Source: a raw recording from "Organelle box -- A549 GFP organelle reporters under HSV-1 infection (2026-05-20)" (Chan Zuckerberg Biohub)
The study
The archive filmed live A549 human lung adenocarcinoma cells, each well carrying one GFP-tagged organelle marker, either uninfected or infected with mCherry-tagged herpes simplex virus 1 (HSV-1) at MOI 3. The collection allows organelle markers to be compared with and without infection.

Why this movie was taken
It is one of 16 infected fields (well B4) with the VPS35 marker; 9 uninfected fields (well A4) are the control. Fields of one well may overlap and are not independent replicates. Four panels show one field. Top left: GFP-VPS35 (retromer / endosomes), a maximum projection that may not span the cells' whole depth. Top right: label-free phase, one plane, reconstructed from brightfield. Bottom left: the virus's mCherry, which fills infected cells, one plane. Bottom right: Hoechst (DNA), one plane. Spinning-disk confocal; 8 frames at 0, 3, 6, 9, 12, 15, 18 and 21 h after virus was added; 0.349 µm per pixel. Fluorescence is shown with gamma 0.7 and fixed contrast; the brightest parts can saturate. Bleaching, drift and focus are uncorrected. Cells can move, divide or detach unseen between frames. Nobody chose this field for what it shows.

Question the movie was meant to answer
Do the VPS35 signal, cell shape, nuclei and viral mCherry change over 21 h after virus addition, and if so when and in which cells?

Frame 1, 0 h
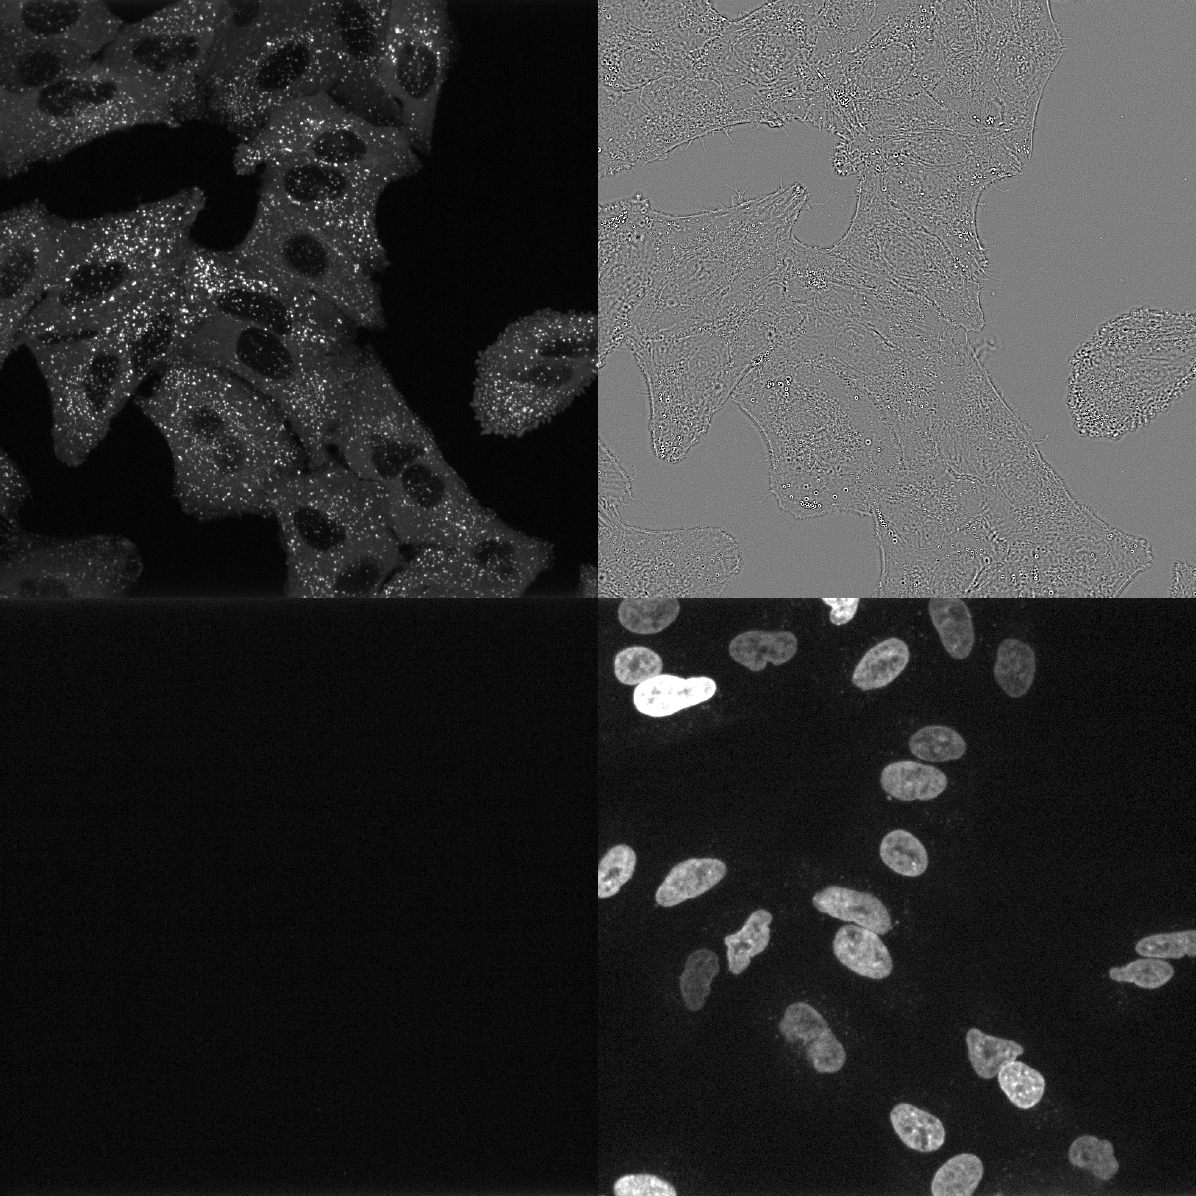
These A549 lung carcinoma cells are at the start of exposure to HSV-1, and none yet makes detectable viral mCherry. VPS35 is the core scaffold of retromer, which is recruited from the cytosol onto endosomes and, in other work, sorts cargo back to the trans-Golgi network or plasma membrane instead of letting it go to lysosomes. GFP-VPS35 fits that cycle here: many discrete puncta, presumably retromer-coated endosomes, lie over a dimmer cytosolic pool, while nuclei exclude most of it. Puncta are scattered out to the cell margins and denser near some nuclei, and their number varies between neighbours.

The cells are flat and well attached, forming a patchy sheet with open gaps; a separate, rough-edged island at one side contains two nuclei. Hoechst shows mostly smooth, oval interphase nuclei with dark, probably nucleolar, areas. A few are lobed and a few much brighter, so variation in nuclear shape and DNA staining precedes any visible infection.

HSV-1 delivers its genome to the nucleus, where it is transcribed and replicated. The dark mCherry channel cannot exclude virus already bound or entering, because the reporter must first be expressed and mature. The experiment now asks whether retromer endosomes, nuclei and adhesion change as individual cells become mCherry-positive.

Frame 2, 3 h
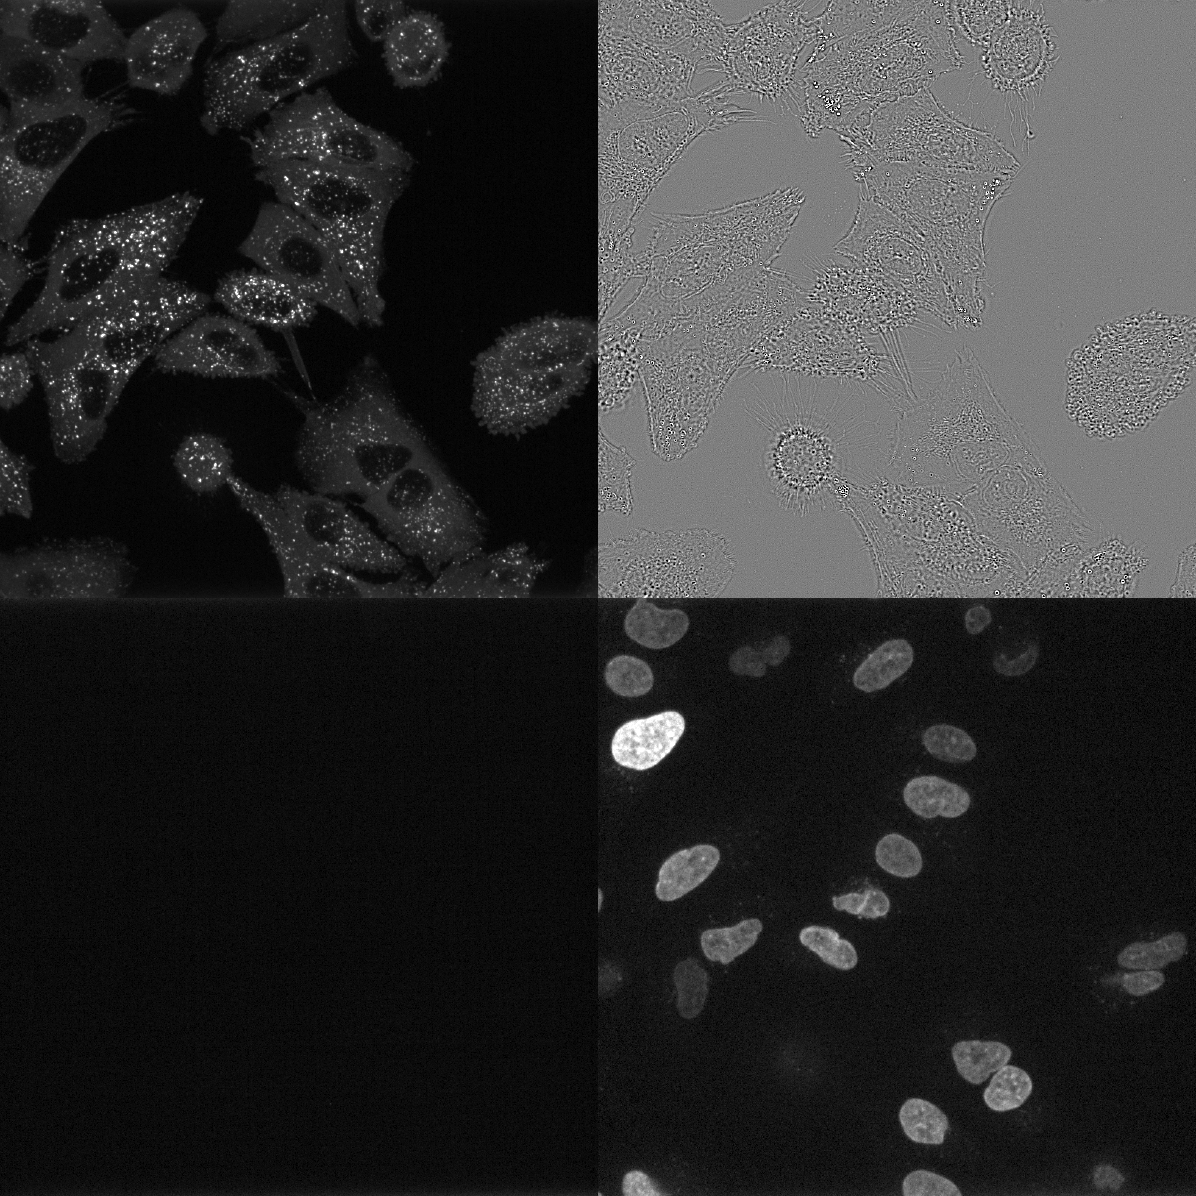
The sheet is pulling apart as many cells shorten and lose spread area, although no cell yet makes detectable viral mCherry. The broad cell with the lobed nucleus has become a ball ringed by radial retraction fibres, which mark its former attachments, and central neighbours have narrowed, trailing fibres as gaps open between them. Cells cover about half the field, down from 62%. Over the same 3 h the uninfected fields did the opposite and spread further, so handling common to both wells is an unlikely cause; something about virus exposure probably drives the adhesion loss and actomyosin contraction. Mitosis could still explain a single ball.

Two central nuclei have become smaller and creased, probably because their contracting cells no longer hold them flat. The ball's DNA is only a faint blur, consistent with its nucleus rising out of the Hoechst plane, so DNA loss cannot be inferred.

VPS35 remains punctate, so retromer still appears to be on endosomes. Puncta crowd together in contracted cells, as expected when the same endosomes occupy less area.

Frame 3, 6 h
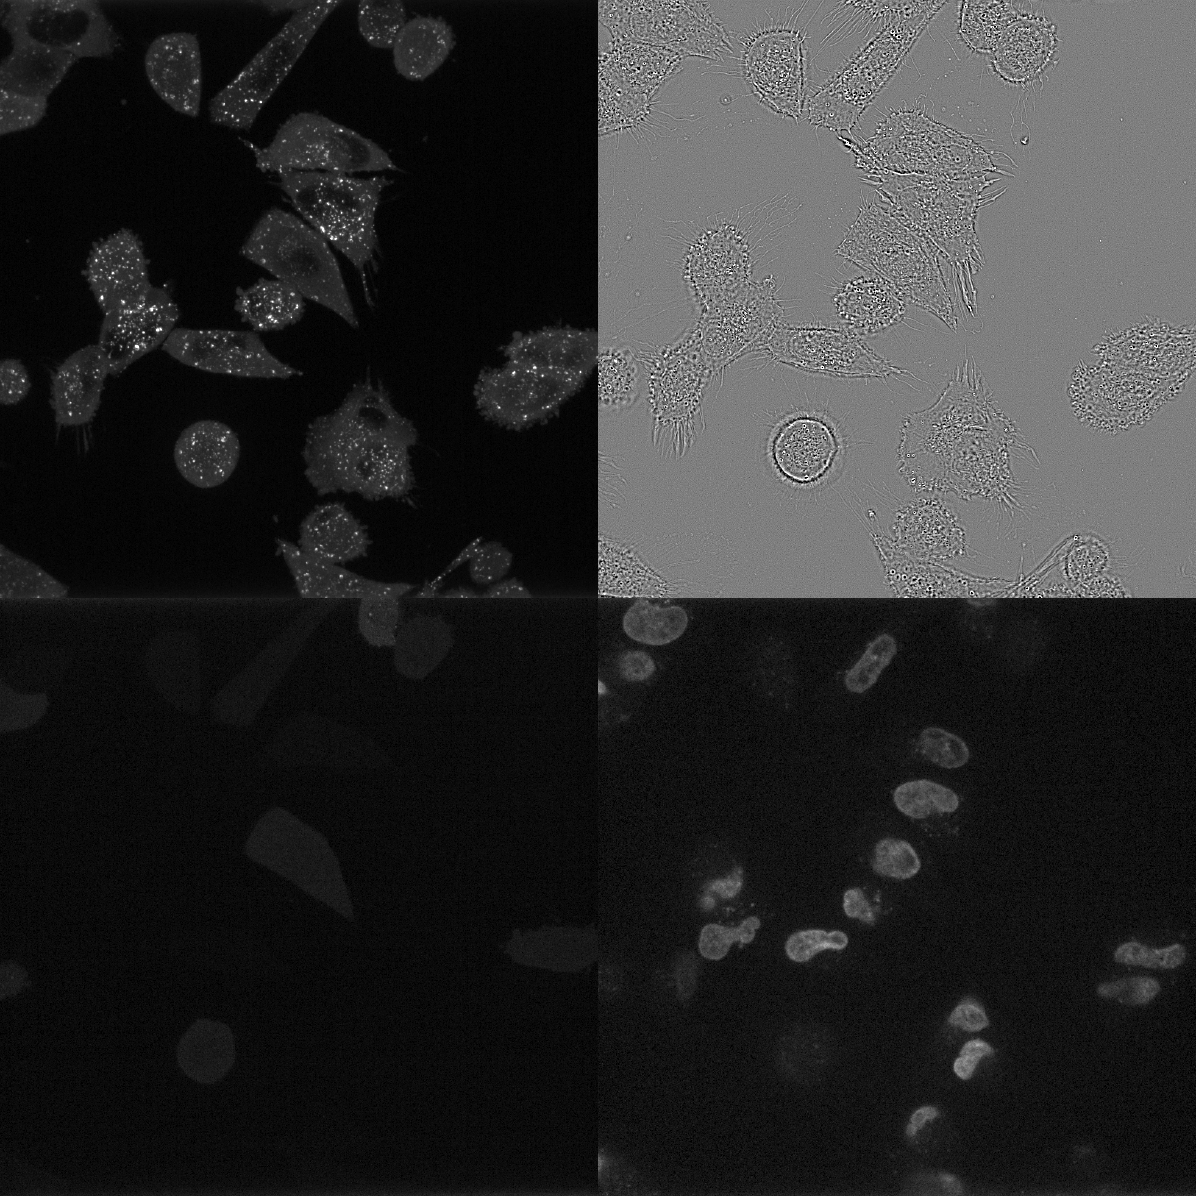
Viral gene expression has now become detectable: faint mCherry fills several cells, including the ball, the rounded pair at the top edge and a still-spread angular cell in the centre. Infection is therefore advancing at different rates. The ball has stayed round for another 3 h and is mCherry-positive, which argues against mitosis, yet a compact neighbour of the angular cell remains negative, so rounding and reporter onset are not tightly coupled. In the two-nucleus island, mCherry stops at a cleft, so it is probably two cells.

Contraction has spread, leaving bare substrate and retraction fibres. Several nuclei are now pinched or dumbbell-shaped, probably from cytoskeletal forces. A few have a stronger Hoechst rim, which could mean expanding viral replication compartments are displacing chromatin, but focus could contribute.

VPS35 puncta persist in positive and negative cells. The angular cell has few over a diffuse pool, but it was already puncta-poor at 3 h, so infection-driven retromer release cannot be inferred.

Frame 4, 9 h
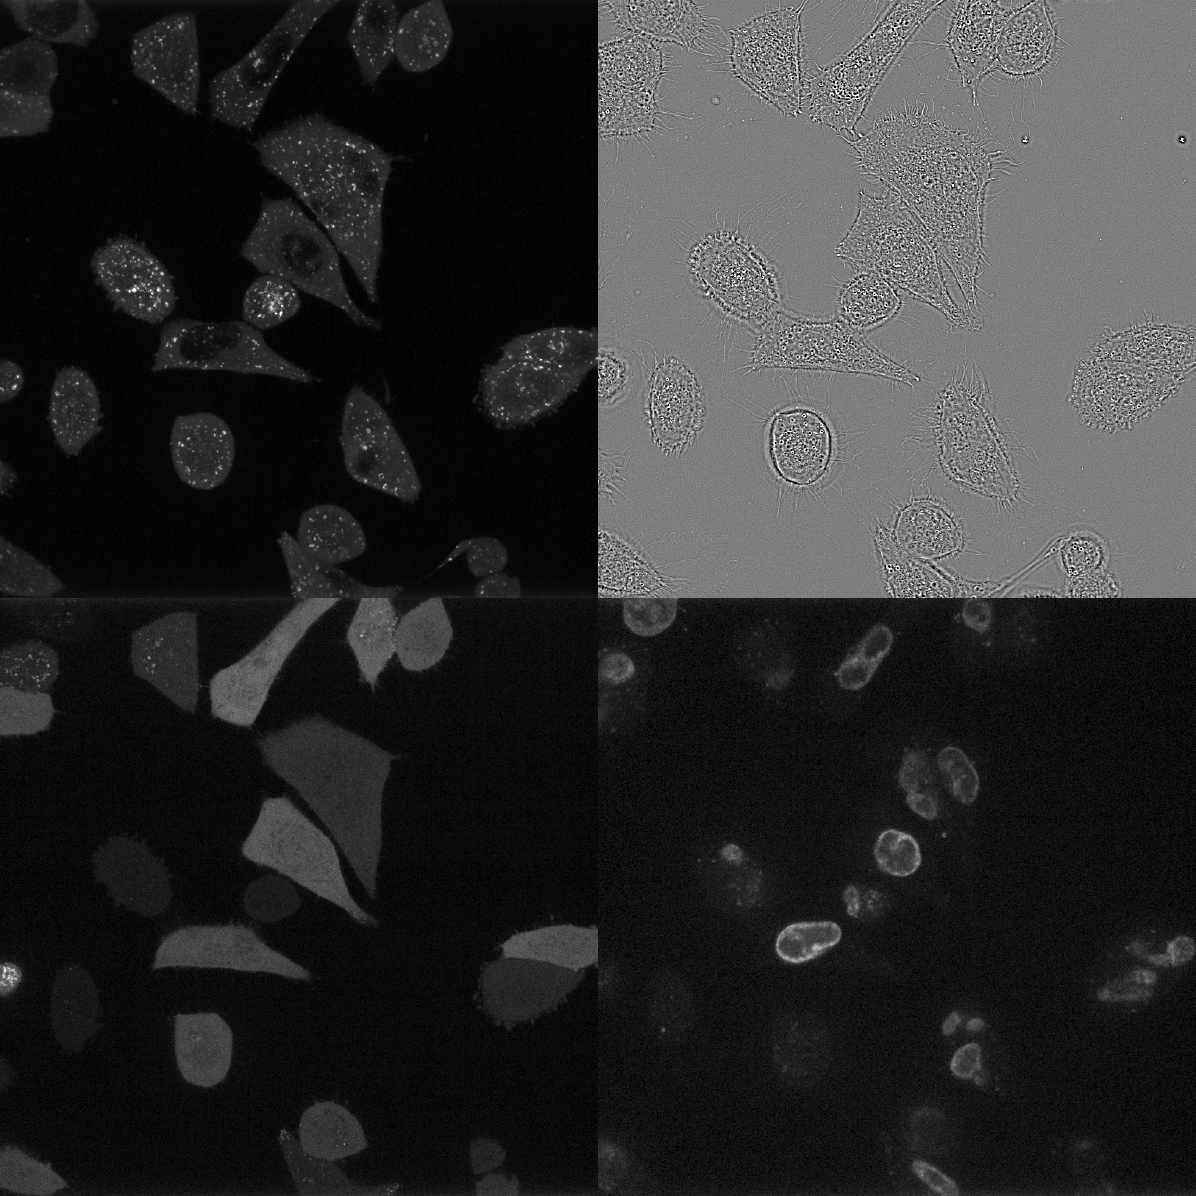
Viral gene expression has accelerated: most cells are now mCherry-positive, although unevenly. The compact neighbour of the angular cell is only faintly positive, and a contracted cell below it with fragmented-looking nuclei remains negative. In the island, mCherry steps sharply at the cleft, supporting two separate cells.

The strongly positive angular cell and the tapered cell below it now have rounder nuclei with Hoechst pushed into a sharp rim. The latter's dumbbell nucleus has become a smooth oval, so its pinching was reversible. Expanding viral replication compartments probably displace chromatin outward, as shown in other HSV-1-infected cells (PMC6832731).

Two stacked central cells now share one outline and several nuclear profiles. At 6 h only the upper one carried mCherry, with a cleft between them; now mCherry is even throughout and the cleft is gone. They very probably fused, as HSV-1 glycoproteins can cause. Left of the centre, three contracted cells have become two; one merged with its neighbour or was lost.

The tapered cell keeps about as many VPS35 puncta as at 6 h, but fewer are bright, so endosomes there may carry less retromer. The compact cell keeps bright ones. Rounding is not one-way: several top-edge cells have become angular again.

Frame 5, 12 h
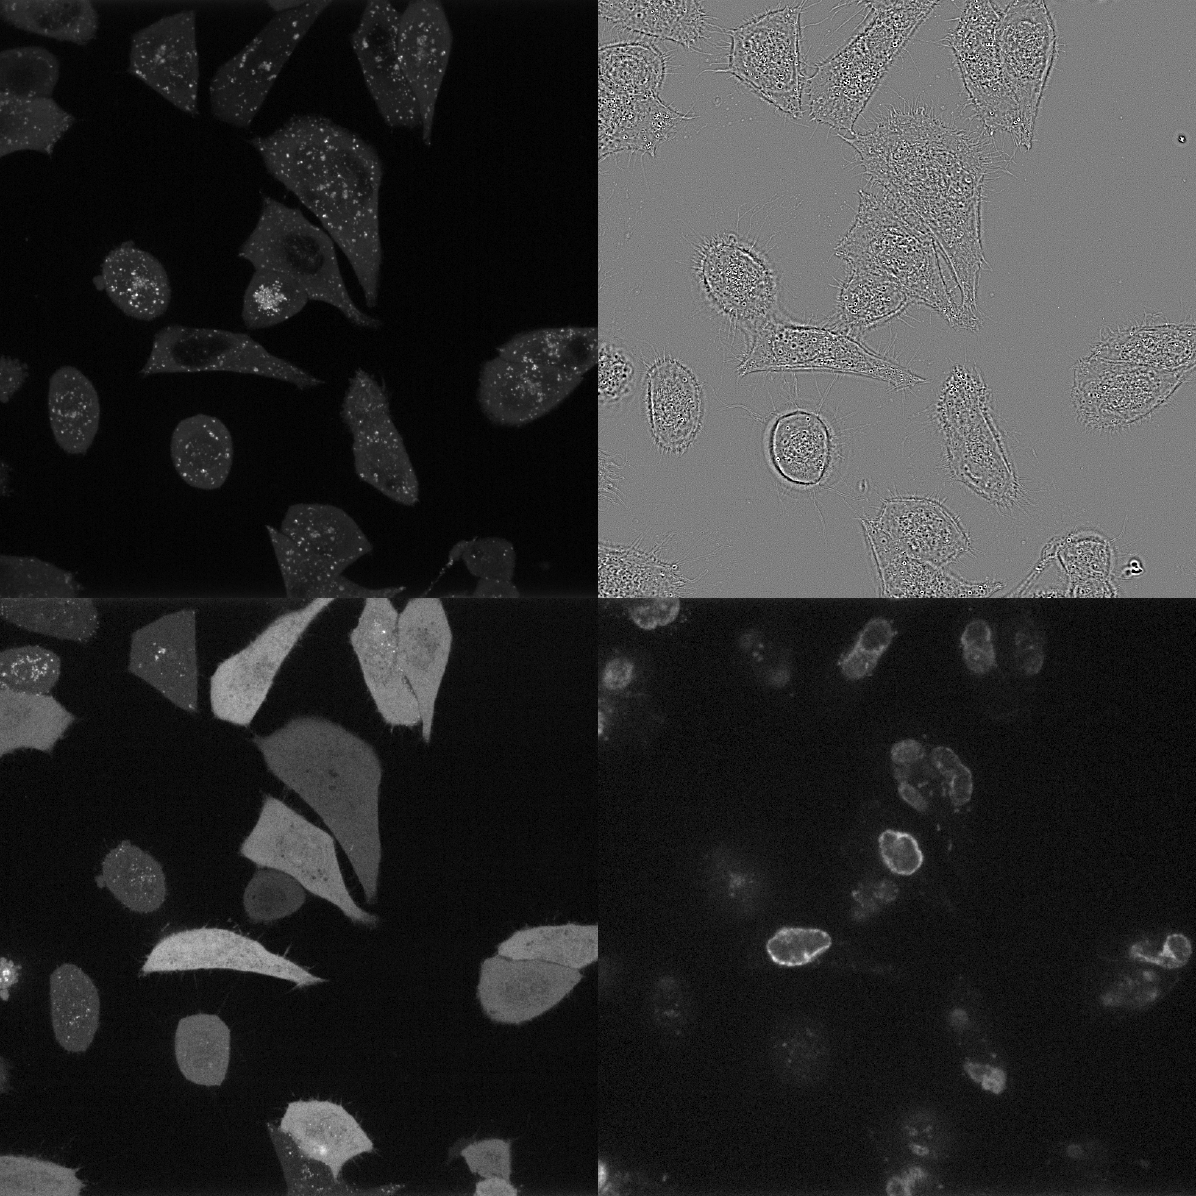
Viral gene expression keeps rising, but cells still differ widely. The tapered cell has brightened strongly, and the compact cells, faint at 9 h, are now clearly positive; the contracted cell with fragmented-looking nuclei remains negative. In the island, the two cells are closer in mCherry but still separated at the cleft. Bright mCherry spots in some cells could be reporter accumulating in lysosomes, while small dark spots in others suggest vacuoles that exclude it.

Several positive cells have re-spread: a top-edge cell has become tapered and the round cell at the lower edge angular. Infection therefore has not abolished adhesion, although the ball stays round. The oval cell left of the centre has pushed out a small mCherry-filled bleb, a first sign of local cortical weakness in a cell that is only modestly positive.

VPS35 has gathered into one dense cluster in the compact neighbour of the angular cell, probably as its endosomes collect near the microtubule-organising centre. Retromer release is thus not uniform. Elsewhere some puncta look larger and softer, suggesting endosome swelling or clustering, or defocus.

The tapered cell's Hoechst rim is now beaded, consistent with further chromatin compaction at the nuclear edge.

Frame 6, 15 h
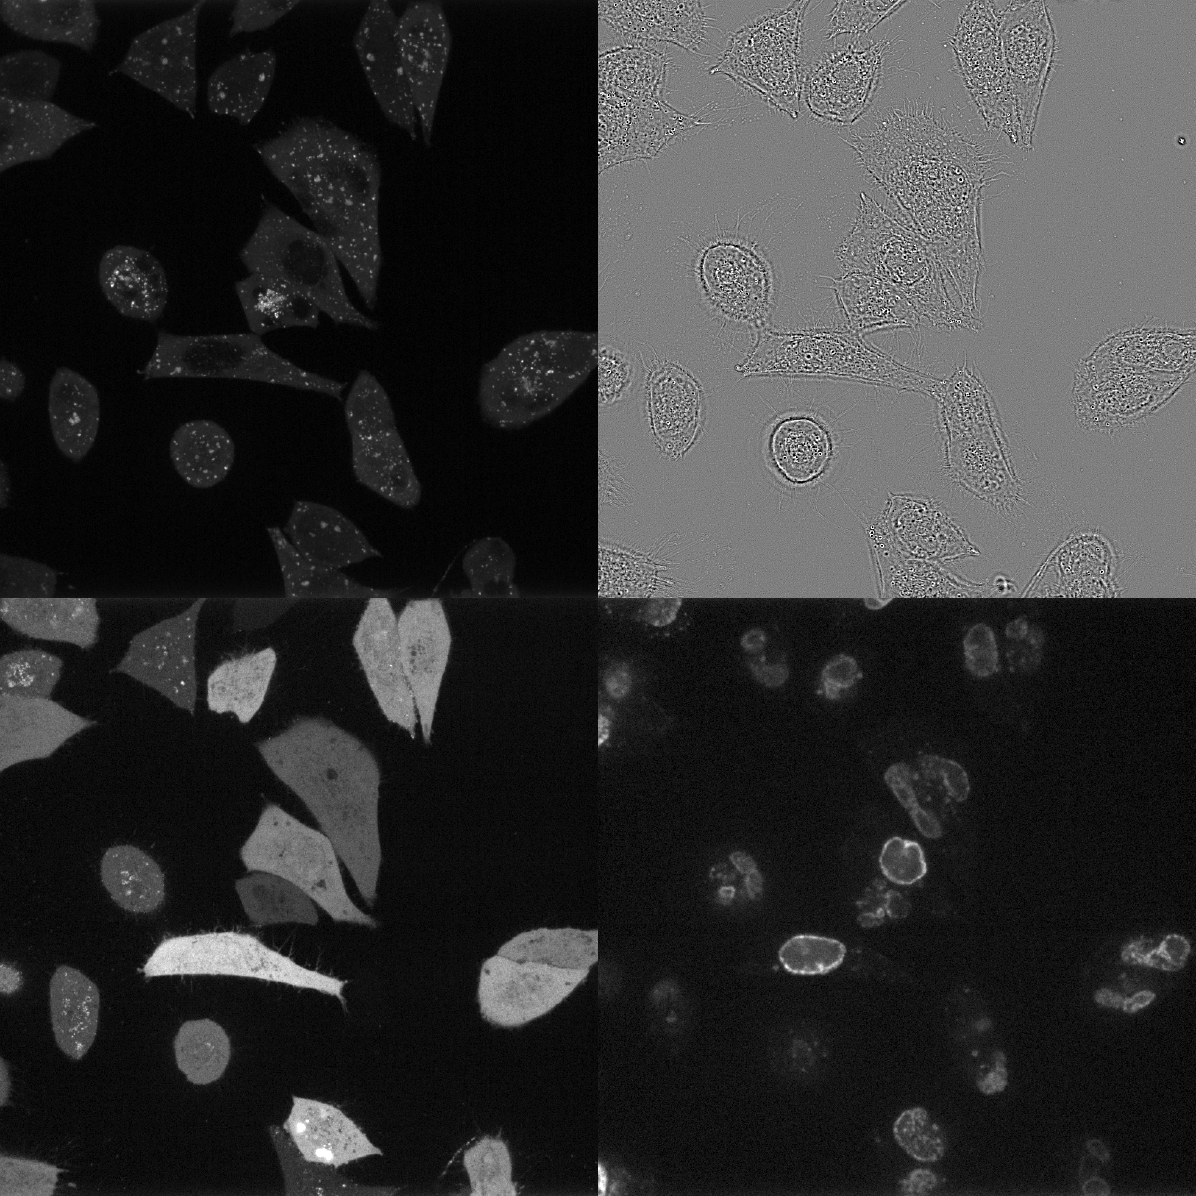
Infected cells keep accumulating viral mCherry, but each on its own schedule. The tapered cell is now the brightest, while the angular cell and the island's upper cell have nearly levelled off, the compact neighbour gains only slowly, and the contracted cell with fragmented-looking nuclei is still negative. In the island, the lower cell has doubled and overtaken the upper one with the cleft intact, strong evidence that they do not share cytoplasm.

Cells are still reshaping in both directions: the long top-edge cell has drawn in its tail, whereas the compact neighbour has spread and become angular, keeping its dense VPS35 cluster. Clustering there therefore did not depend on rounding. The oval cell's bleb is gone, so it was transient.

The lower-edge cell has brightened, built up intense mCherry masses (perhaps aggregates or lysosomes) and shows fewer bright VPS35 puncta. In the top-edge pair, two cells with nearly equal mCherry differ: the tailed one keeps many bright puncta and its partner few, so reporter level alone does not predict retromer loss.

Spots excluding mCherry have grown in the probable syncytium, the largest now about 4 µm across, supporting vacuolation. The angular and tapered cells retain sharp Hoechst rims, so marginal chromatin is a sustained state.

